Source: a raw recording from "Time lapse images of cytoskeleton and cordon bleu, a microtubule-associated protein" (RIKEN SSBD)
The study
The authors ask how microtubules affect condensate formation and actin assembly by the actin nucleator Cobl (cordon-bleu) at epithelial junctions, using cell recordings and assays with purified proteins.

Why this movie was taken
It is a cell-free TIRF actin polymerization assay without Cobl, one of several recordings made to compare actin alone, actin with microtubules, and actin with Cobl and microtubules. Actin monomers (1 µM rabbit skeletal muscle actin, 20% Alexa Fluor 488-labelled; grey) were mixed into polymerization buffer with 8 µM taxol-stabilized microtubules, at room temperature in 0.5% methylcellulose, on glass coated with inactivated (NEM) myosin to tether filaments. Concentrations are from the general protocol. Only actin is imaged, so the microtubules cannot be seen. Single panel, 0.16 µm per pixel, field 82 µm; 91 frames, 10 s apart, 0 to 15 min. The delay from mixing to the first frame is unknown. TIRF shows only what is near the glass. Lightly smoothed, fixed contrast; no bleach or drift correction; brightness is not comparable between movies.

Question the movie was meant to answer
When microtubules are present but Cobl is not, does actin assemble into filaments, and if so how many, how fast and in what arrangement?

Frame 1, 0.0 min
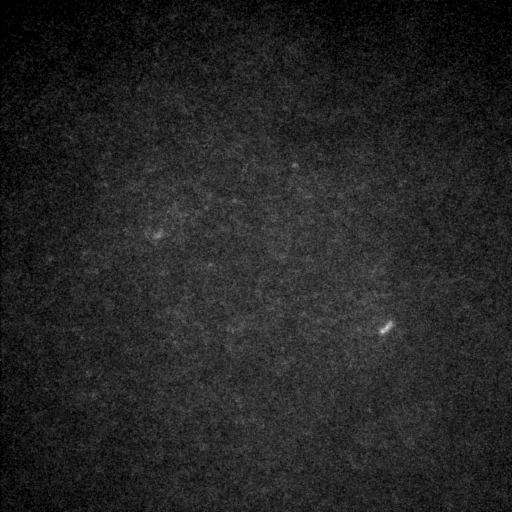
The system is purified actin deciding whether to polymerize with no nucleator to help it. Actin monomers bind ATP and add to filament ends, fastest at the barbed end, but starting a filament is hard because dimers and trimers fall apart before a stable seed forms. In other work, 1 µM Mg-ATP actin sits well above the barbed-end critical concentration of about 0.1 µM, so any seed that survives should elongate by very roughly 10 subunits per second, or 1–2 µm per minute, while new seeds stay rare. Cobl normally eases that barrier by gathering monomers through its WH2 domains. It is absent here, so the movie tests whether unlabelled, taxol-stabilized microtubules alone change how often actin nucleates or how its filaments are arranged, for example by trapping or aligning them.

At this point almost all the actin appears unpolymerized: labelled monomers probably give much of the diffuse haze near the glass, and no filament network is present. One short rod, about 2.5 µm long, stands out and is probably an early filament, though a small bundle or preformed fragment is possible. A fainter patch and a few dots could be young seeds, aggregates or adsorbed actin; growth will tell them apart. Because the mixing delay is unknown, this is not a true time zero.

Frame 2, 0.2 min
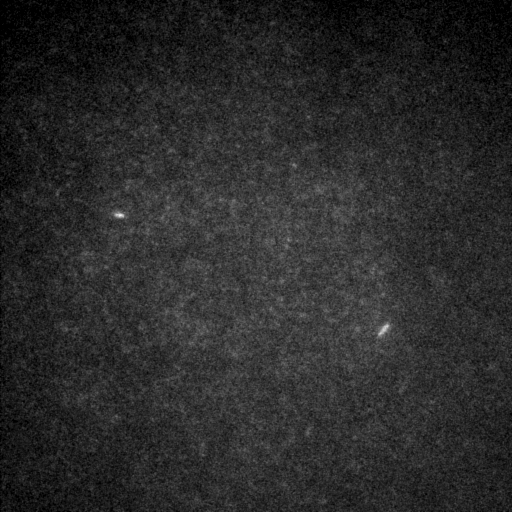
Actin filaments seem to be reaching the surface already formed, rather than nucleating there. A second short rod, about 1.8 µm long, has appeared where there was nothing 10 s ago. To grow that long from a new seed, it would have to add roughly 60 subunits per second, several times faster than 1 µM actin should allow. It probably assembled in solution and then settled into the thin layer near the glass, where NEM-myosin can hold it. The faint patch, which lay about 7 µm away, is gone, so it may have been this same filament slightly above the glass, or a separate one that drifted off.

The first rod keeps its angle and its length of about 2.5 µm and shifts by only about half a micrometre, which suggests loose tethering. The expected growth over 10 s, 0.2–0.3 µm, is too small to judge here. Two obvious rods in the whole field still fit slow spontaneous nucleation, with no sign yet that microtubules promote it.

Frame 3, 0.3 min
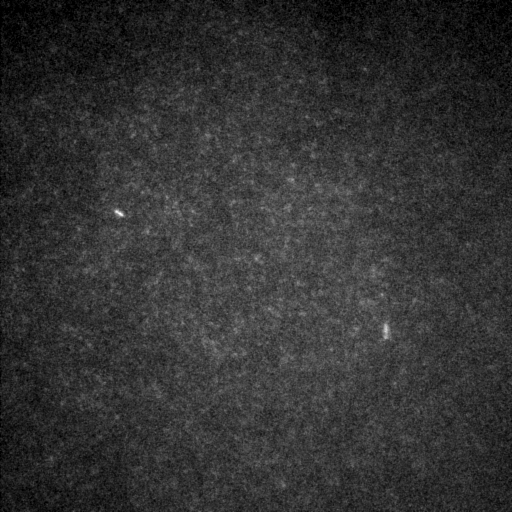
The two actin filaments are now swivelling in place, as expected if each is held at one or a few closely spaced points, probably by NEM-myosin. The first rod turns by roughly 45° while its centre moves only about 0.4 µm. One end sweeps about three times as far as the other, so its pivot probably lies nearer the quieter end. The second turns by about 30° around an almost fixed centre. A free rod crowded by methylcellulose should slide along its axis more easily than it turns, so turning without travel favours a tether. An unseen microtubule could hold them too, but nothing here requires one.

Both filaments stay straight, as expected for lengths well below actin's roughly 10 µm persistence length. Their lengths, about 2.7 and 1.7 µm, are unchanged within error, so elongation cannot be judged yet. No further filament has clearly appeared; the faint specks do not persist convincingly, so nucleation still looks rare.

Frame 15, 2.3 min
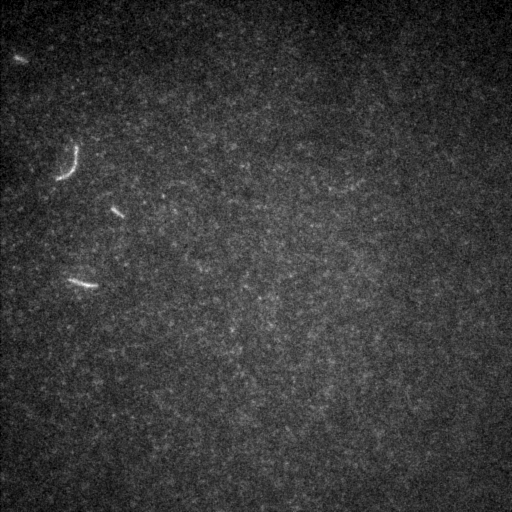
Free actin is now elongating slowly while preassembled filaments keep arriving at the glass. The persistent short filament has lengthened from about 1.7–1.8 to 2.4 µm. That average, roughly 0.3 µm per minute or 2 subunits per second, is well below the rate predicted for 1 µM actin; less polymerizable actin is one possible reason. The haze and its specks brightened by about half in the first minute and then held steady, so labelled actin may have been collecting near the glass, although a settling focus would look the same.

Three more filaments have appeared. Two were already about 4 and 7 µm long when first visible, too long to have grown there in 10 s, so they probably formed in solution. The longest keeps one end nearly fixed while the rest bends into a hook, which fits end tethering plus thermal bending. The roughly 4 µm filament shifts, then swivels and reaches about 5 µm.

The first rod drifted almost 3 µm and vanished, so its tether was weak or only transient. Four clear filaments, without bundles or a common alignment, give no sign of strong nucleation or organization by microtubules.

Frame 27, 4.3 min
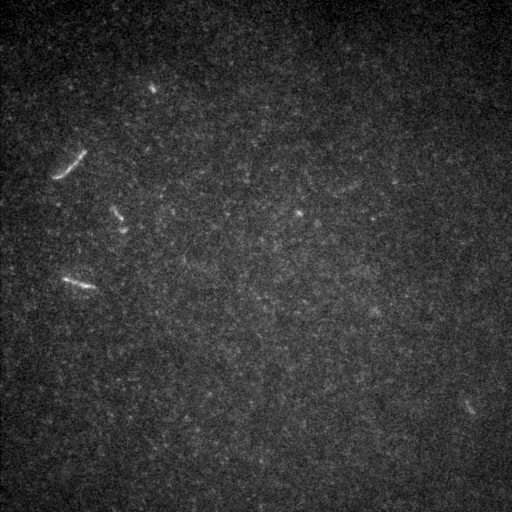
The tethered actin filaments are growing slowly or not at all, while few others reach the glass. The 7–7.5 µm filament has not lengthened since it arrived, the one of about 6 µm shows no change beyond measuring error, and the short filament gains only about 0.3 µm, to roughly 2.7 µm. Over two minutes that is about 1 subunit per second at most, and none for the longest. Low polymerizable actin or blocked barbed ends could explain it; these frames cannot tell which.

The 6 µm filament holds one end nearly fixed while the rest arcs, hooks and straightens, so it is not aligned along a stiff microtubule. The longest filament stays hooked for over a minute, with both ends almost stationary, then straightens by 4.0 min. Thermal bending alone would not hold that shape so long, so a second contact, probably NEM-myosin, likely let go.

One short filament drifted out of the field. A faint rod and a few bright specks have newly appeared, possibly young or passing filaments. Filaments at the glass remain few, with no visible network or bundles, although nucleation in solution could be running ahead of what arrives here.

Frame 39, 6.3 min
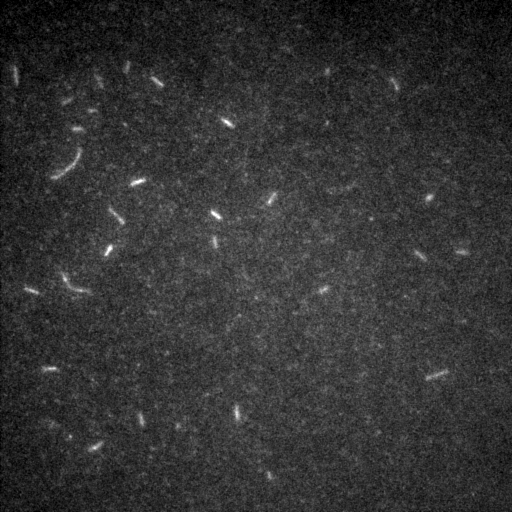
Actin is now entering a phase of abundant filament accumulation: clear filaments at the glass rise from three or four to more than twenty, mostly after about 5.3 min. Most newcomers are only about 1.5–2.7 µm long, which fits a cohort of similar age. They probably formed spontaneously in solution over the preceding minutes, and methylcellulose crowding then pressed them to the surface once they were long enough, so surface counts lag behind nucleation in solution.

Individual rods elongate as well. Two that can be followed from about 4.5 min grow from about 1.4 to 2.4 µm and from 3.1 to 3.8 µm, or roughly 0.4–0.6 µm per minute (2.5–3.5 subunits per second), and the persistent short filament reaches 3.7 µm. The oldest long one stays near 7.5 µm, so a general monomer shortage is less likely than a blocked barbed end on it. It also hooks again at 5.0 min, with its free end back where it was held before, as a fixed tether site there would allow.

The filaments point in many directions and stay separate, so microtubules are not visibly aligning or bundling them. Whether they aid nucleation needs the actin-only comparison.

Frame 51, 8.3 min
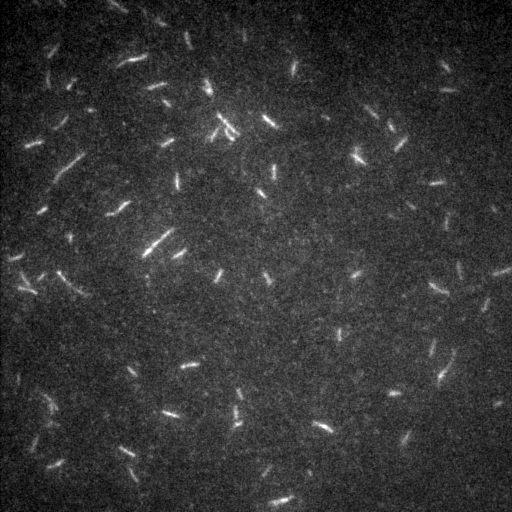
Spontaneously nucleated actin filaments are accumulating at the glass faster than individual filaments are lengthening. Their number climbs steadily, from about 25 to roughly 65, while typical length rises only from about 2–2.5 to 2.5–3.5 µm. Most of the added polymer near the glass therefore comes from new arrivals, probably nucleated in solution earlier. Fragmentation could also raise the count, but no break is clearly seen.

The persistent short filament reaches about 4.5 µm, roughly 0.3–0.4 µm per minute, while the longest stays near 7 µm, still consistent with a blocked barbed end. Another filament appeared within 20 s at about 6 µm. It is brighter along one half, so it may be two overlapping or annealing filaments rather than one that grew there.

Several filaments meet in V shapes or cross, but one such pair joins, separates and crosses again within a minute. These are probably loose contacts, not branches or stable bundles. Orientations remain mixed, giving no evidence of alignment by microtubules.

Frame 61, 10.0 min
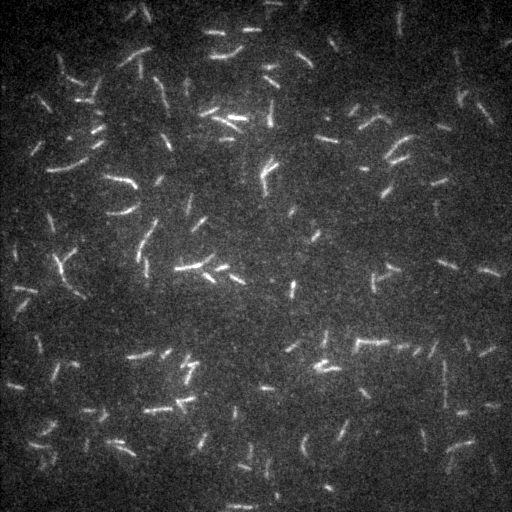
Actin is still building up at the glass, with no sign yet of a plateau. Filament number rises from about 65 to roughly 100, while typical length goes only from about 2.5–3.5 to 3–4 µm. Arrivals therefore still add more polymer than elongation does. Rods of about 1 µm or less are still present, so nucleation is probably continuing, though some may be fragments or filaments only partly near the glass.

The persistent short filament reaches roughly 5–5.5 µm, again near 0.5 µm per minute, so usable monomer remains. The oldest long filament stays close to 7 µm, strengthening the case for a blocked barbed end.

Filaments now meet often, but the contacts are weak. Near that short filament, two met end to end as a sharp L, stayed in contact as one curved, then separated within a minute; this was neither stable annealing nor a kink. The remaining V and Y shapes are probably similar crossings. Orientations stay mixed without lasting bundles, so microtubules still impose no visible order.

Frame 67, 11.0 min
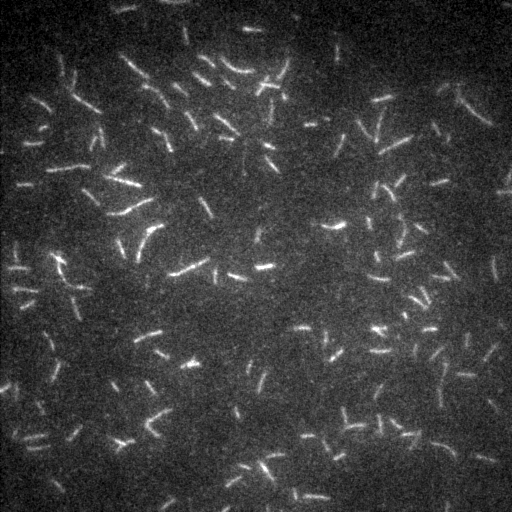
Actin is still accumulating near the glass even as short filaments exchange with solution. Visible filaments rise from about 100 to perhaps 120–130, and the total filament length in the field grows by about a quarter in this minute, while typical length edges up to about 3.5 µm. There is no plateau yet.

Retention appears to depend on length. Several filaments of about 7 µm keep an end or most of their position while bending, whereas many short rods appear, move or leave between 10 s views. Longer filaments probably meet more NEM-myosin tethers and diffuse more slowly; methylcellulose keeps the short ones near the surface without fixing them.

The persistent short filament, followed since 0.2 min, lengthens abruptly from about 5.6 to 8.3 µm within 10 s at 10.3 min and remains extended, bending as one. Monomer addition is too slow for this, so end-to-end annealing, a stable overlap, or a hidden segment reaching the glass is more likely. Elsewhere a three-filament cluster comes apart within about 20 s, supporting loose contacts rather than branching. Orientations remain mixed, with no visible template from microtubules.

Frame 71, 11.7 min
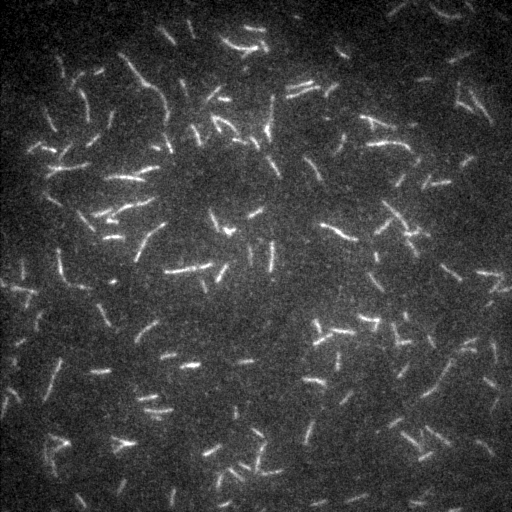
The actin population is still growing over these 40 s, while short filaments keep exchanging with solution and the longer ones stay tethered. The count is near 130 and typical length 3.5–4 µm; the total filament length at the glass rises by roughly a tenth, more than it varies between neighbouring frames, so arrivals and elongation together still outrun losses.

The clearest event is a possible end-to-end joining. Two roughly 6 µm filaments come end to end by 11.3 min and are continuous from 11.5 min, giving a smoothly curved filament of about 12–13 µm. The extra brightness at the junction suggests overlapping ends, so annealing is possible but unproven; the pair may still separate. If annealing is real, it would lengthen filaments without consuming monomer.

Nearby, a hooked 7 µm filament sheds what was probably a short overlapping one, tightens its curve, then relaxes, still anchored. Other side contacts also come and go, supporting loose crossing over branching. Orientations stay mixed, still with no visible microtubule template.

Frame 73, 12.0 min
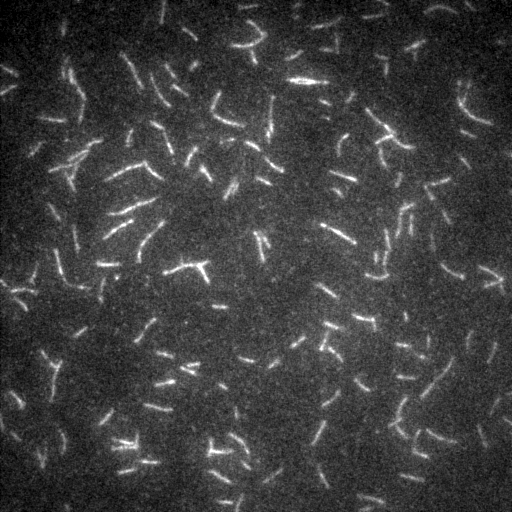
Actin filaments are meeting and parting at the glass faster than they grow, and the joining I flagged as possible annealing has come undone. By 11.8 min the 12–13 µm filament is two again, and both pieces stay roughly 6 µm long. That matches the original pair, so it was most likely overlapping ends held briefly, although a break at a fresh junction cannot be excluded.

Other contacts form the same way. A tethered filament of about 7 µm is met near its end by a separate short one, making a Y that looks like a branch but arose by encounter. Nearby, two separate filaments meet end to end at a sharp angle. Two parallel filaments slide into a bright, partly overlapping pair by 12.0 min; methylcellulose crowding may favour such side contact, but whether it lasts is unknown.

The count is now about 135–145 and typical length just under 4 µm. Growth over 20 s is barely above the scatter between frames, but the total filament length has risen by about a fifth since 11.0 min, so assembly is continuing. Orientations remain mixed, without microtubule-like tracks.

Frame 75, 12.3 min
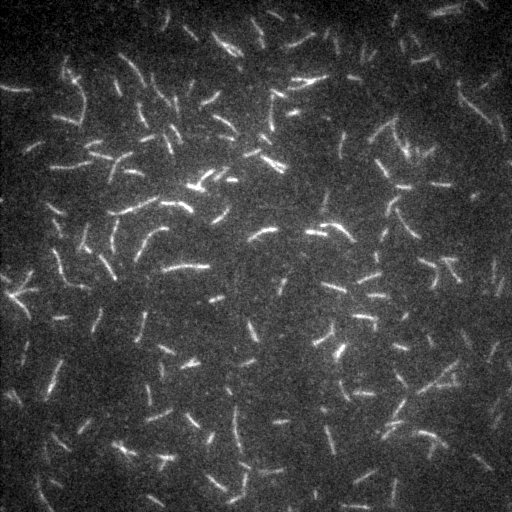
Bare actin filaments are not holding on to one another: the contacts noted at 12.0 min loosen or break within 10–20 s. The Y on the tethered 7 µm filament has lost its short arm by 12.2 min, and the long filament then flexes nearly straight at unchanged length, so it was an encounter and not a branch. The bright parallel pair splays into a V, so methylcellulose crowding alone does not keep it bundled. Sharp end-to-end pairs also separate, while new contacts form elsewhere.

With no crosslinker known to be present, this is what filaments meeting by diffusion should do. In other work, purified actin filaments diffused freely past stabilized microtubules and bound them only once a linking protein was added [PMC12402178], which could explain why no tracks appear.

Several 7–9 µm filaments stay anchored, one curling its free end, while short neighbours turn over. The count is about 140–150. The gain over 20 s is within the scatter, but the slow rise in total filament length since 11 min carries on.

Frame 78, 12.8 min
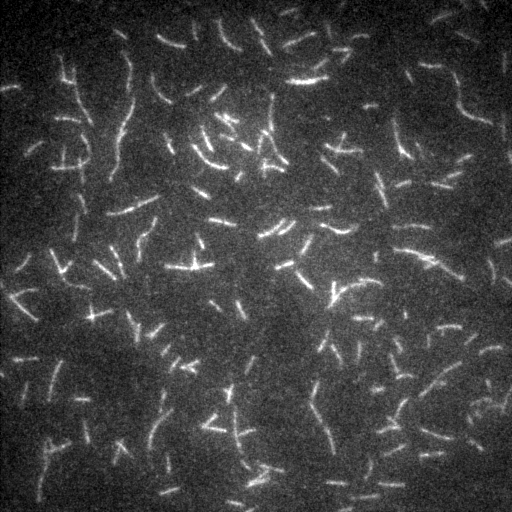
Actin filaments are now making longer composite chains by meeting end to end, as total polymer keeps rising slowly. A wavy, nearly continuous chain of about 20 µm appears within the last 10 s. Just before, its lower part was a filament of roughly 7 µm, another of about 5.6 µm and a bright rod of about 2 µm between them, with a further filament beyond. Monomer addition could not do that, so several filaments have probably lined up or overlapped at their ends; the extra brightness near the lower joint suggests overlap there for now. Annealing is possible, but the earlier 12–13 µm joining came apart, so persistence is the test.

Side contacts look reversible rather than simply failing: one splayed pair closes into a bright bar, loosens, then closes again. Methylcellulose crowding may draw the filaments together while thermal motion reopens them. A closed triangle of filaments forms and disperses within about 20 s, and a short rod meets the anchored 7.5 µm filament as a T, again by encounter.

The count is about 140–150, and the total filament length is up by nearly a tenth since 12.3 min. Orientations remain mixed. The new chain's waviness argues against close attachment to a stiff, straight microtubule.

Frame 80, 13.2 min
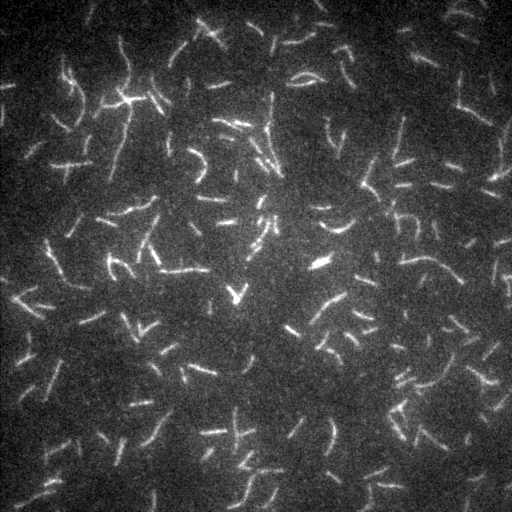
Actin is still making composite chains by loose end contacts, and the roughly 20 µm chain now gives a clearer answer. By 13.0 min its middle shows two offset ends lying side by side, and by 13.2 min the two halves still follow the same path while another filament crosses at that joint. That junction is therefore probably overlap rather than annealing. The lower piece now measures about 16 µm, close to the sum of the three filaments that met there, and the extra brightness at its lower joint has gone. Those smaller joints could therefore be annealed. Elsewhere, a bent filament of about 12 µm is reduced to a roughly 6 µm segment, and a smooth S sharpens into an L, as two filaments hinged at their ends would do.

The bright side-by-side pair splays, then opens into a lens with its ends still close, so crowding by methylcellulose does not zip it permanently. The T has lost its short arm while its 7.5 µm partner stays tethered.

The count is about 140–160, and total filament length keeps rising slowly, still without microtubule-like alignment.

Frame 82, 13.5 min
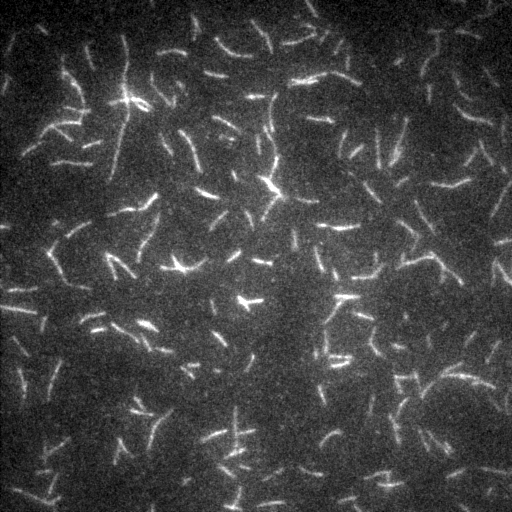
Actin continues to rearrange at the glass, and its tethered filaments repeatedly pick up and lose short partners. The anchored 7.5 µm filament, which had lost its short arm, is met again by 13.5 min, this time near its middle, while another T sheds its stem. A lasting branch would keep its position, so these are again encounters.

Side contacts vary in lifetime. The lens closes into a bright bar by 13.3 min, then partly reopens as another filament meets its end. A bright pair of short filaments stays together throughout, but its V narrows and then becomes a crossing, so the contact point slides rather than being fixed. Weak crowding by methylcellulose probably explains both.

The 20 µm chain now persists for about 40 s, longer than the earlier 12–13 µm joining, with NEM-myosin probably holding both halves. Another zigzag chain of similar length forms nearby, its bright middle suggesting overlap rather than annealing. The count is about 145–160; growth cannot be resolved within these 20 s, though the total is about half as large again as at 11.0 min. Orientations remain mixed, without clear microtubule templating.

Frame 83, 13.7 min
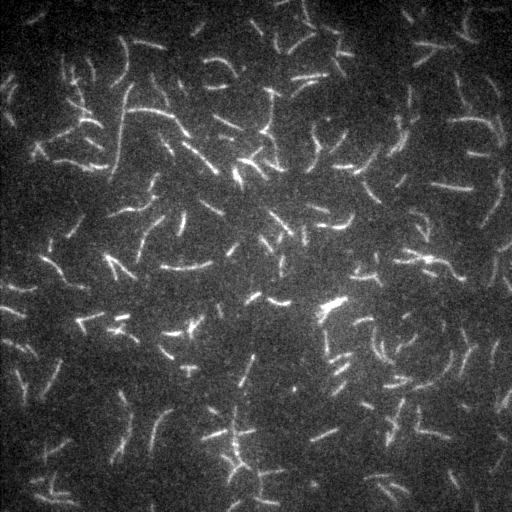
Actin's composite chains are coming apart within one 10 s step, which settles the middle joint of the roughly 20 µm chain as overlap. Its upper filament, about 8 µm, has swung aside and curled, while the lower one stays in place at about 16 µm. Their facing ends had probably lain side by side. The lower one carries no extra-bright stretch along its length, as a doubled overlap would give, so it is a good candidate for annealing within itself. A separate filament now abuts its side as a T. The zigzag chain has also lost its lower half.

The short arm on the anchored filament is gone again, leaving a smooth arc of about 8 µm, so that contact was another encounter. The sliding bright pair has probably separated into two short rods. Elsewhere several filaments gather into a thick, bright bar about 5 µm long, perhaps drawn together by methylcellulose crowding, and a sharp V persists, so contact lifetimes vary.

The count is about 145–160, and one 10 s step is too short to see growth. Orientations stay mixed, and no microtubule-like track appears.

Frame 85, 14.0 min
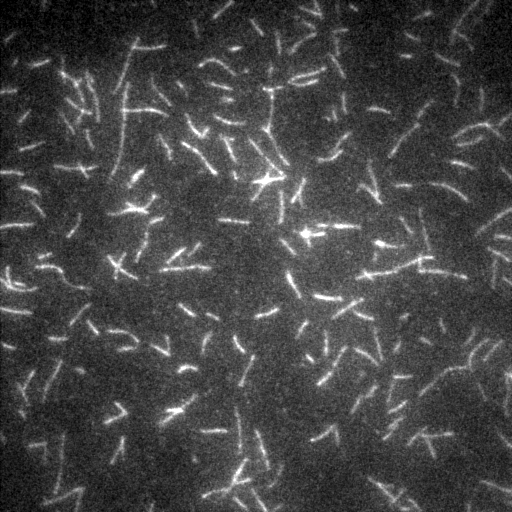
Actin's thickest association so far has dissolved, so unlinked filaments gather and scatter within one or two frames. By 13.8 min the bright 5 µm bar has opened into a three-armed star, and by 14.0 min separate rods lie there. The sharp V did not last either: its arms separate, then cross as an X. The anchored 8 µm filament gains a short arm at its end and loses it again. New bright clusters form nearby, so depletion by methylcellulose probably keeps drawing filaments together too weakly to hold them.

The curled upper filament straightens and lines up with the 16 µm one by 13.8 min, then lies beside its tip, so this pair repeatedly overlaps without joining. The lower filament still looks continuous. The T on its side persists for 20 s, but as other Ts have detached, neighbouring NEM-myosin tethers are likelier than a true branch.

The count has reached roughly 150–175, and total filament length has risen by perhaps a tenth in these 20 s, a little above the usual rate, so new filaments are still arriving. Orientations remain mixed, with no sign of microtubule tracks.

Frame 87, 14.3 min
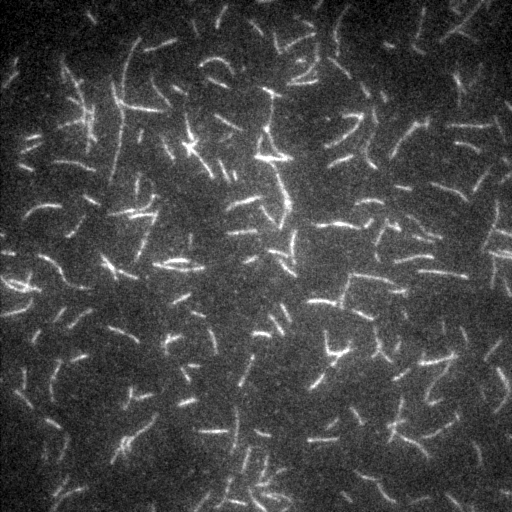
Actin is still being reshuffled by reversible contacts as its total at the glass slowly rises. The 16 µm filament and its 8 µm partner line up as one smooth curve at 14.2 min, but by 14.3 min a short free end splays away where they meet. They probably still overlap rather than having annealed. The T arm on the long filament briefly seems to extend across both sides of it. That favours a crossing filament over a branch, consistent with the absence of any known branching factor.

Elsewhere, the bright clusters near the centre scatter within 10 s, while other filaments gather into a triangle beside them. A pair that met at a shallow angle closes into a lens, and a 13 µm chain breaks into differently angled pieces. Weak crowding by methylcellulose could explain both gathering and release. Several filaments, including an S-shaped one of about 10 µm, barely move and are probably held at several points by NEM-myosin.

The count is roughly 155–180, with no growth resolvable in this 20 s step alone. Orientations stay mixed, without visible microtubule guidance.

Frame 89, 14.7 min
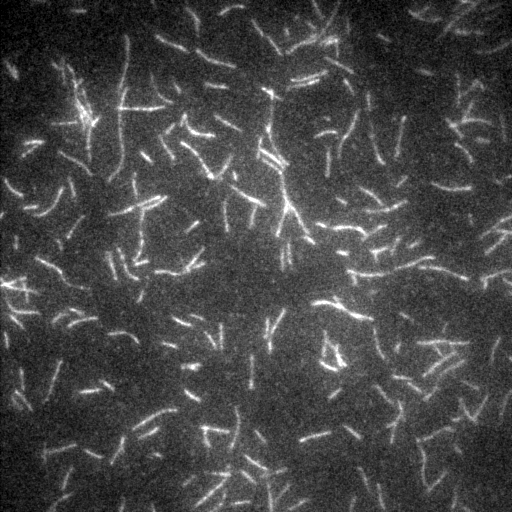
Actin filaments make most of their larger shapes simply by touching, and the 16 µm filament and its 8 µm partner now show it directly. By 14.5 min their facing ends are visibly offset, and by 14.7 min they line up again as one apparent filament, so this pair overlaps rather than having annealed. The T on its side has now lasted about a minute while its arm bends and straightens. That is unusually long, but probably reflects neighbouring NEM-myosin tethers, since no branching factor is known to be present.

An inverted Y forms on the tethered central filament when an arm of about 5 µm appears within 10 s, far too fast for monomer addition. The triangle above it collapses toward near-parallel rods, while the lens opens into an arc. Near the upper left, several long filaments gather into a bright brush, perhaps through methylcellulose crowding and shared tethering.

The S-shaped filament barely moves. The count holds at roughly 155–180 and typical length is now above 4 µm; growth in 20 s is within the scatter, and no clear microtubule guidance appears.

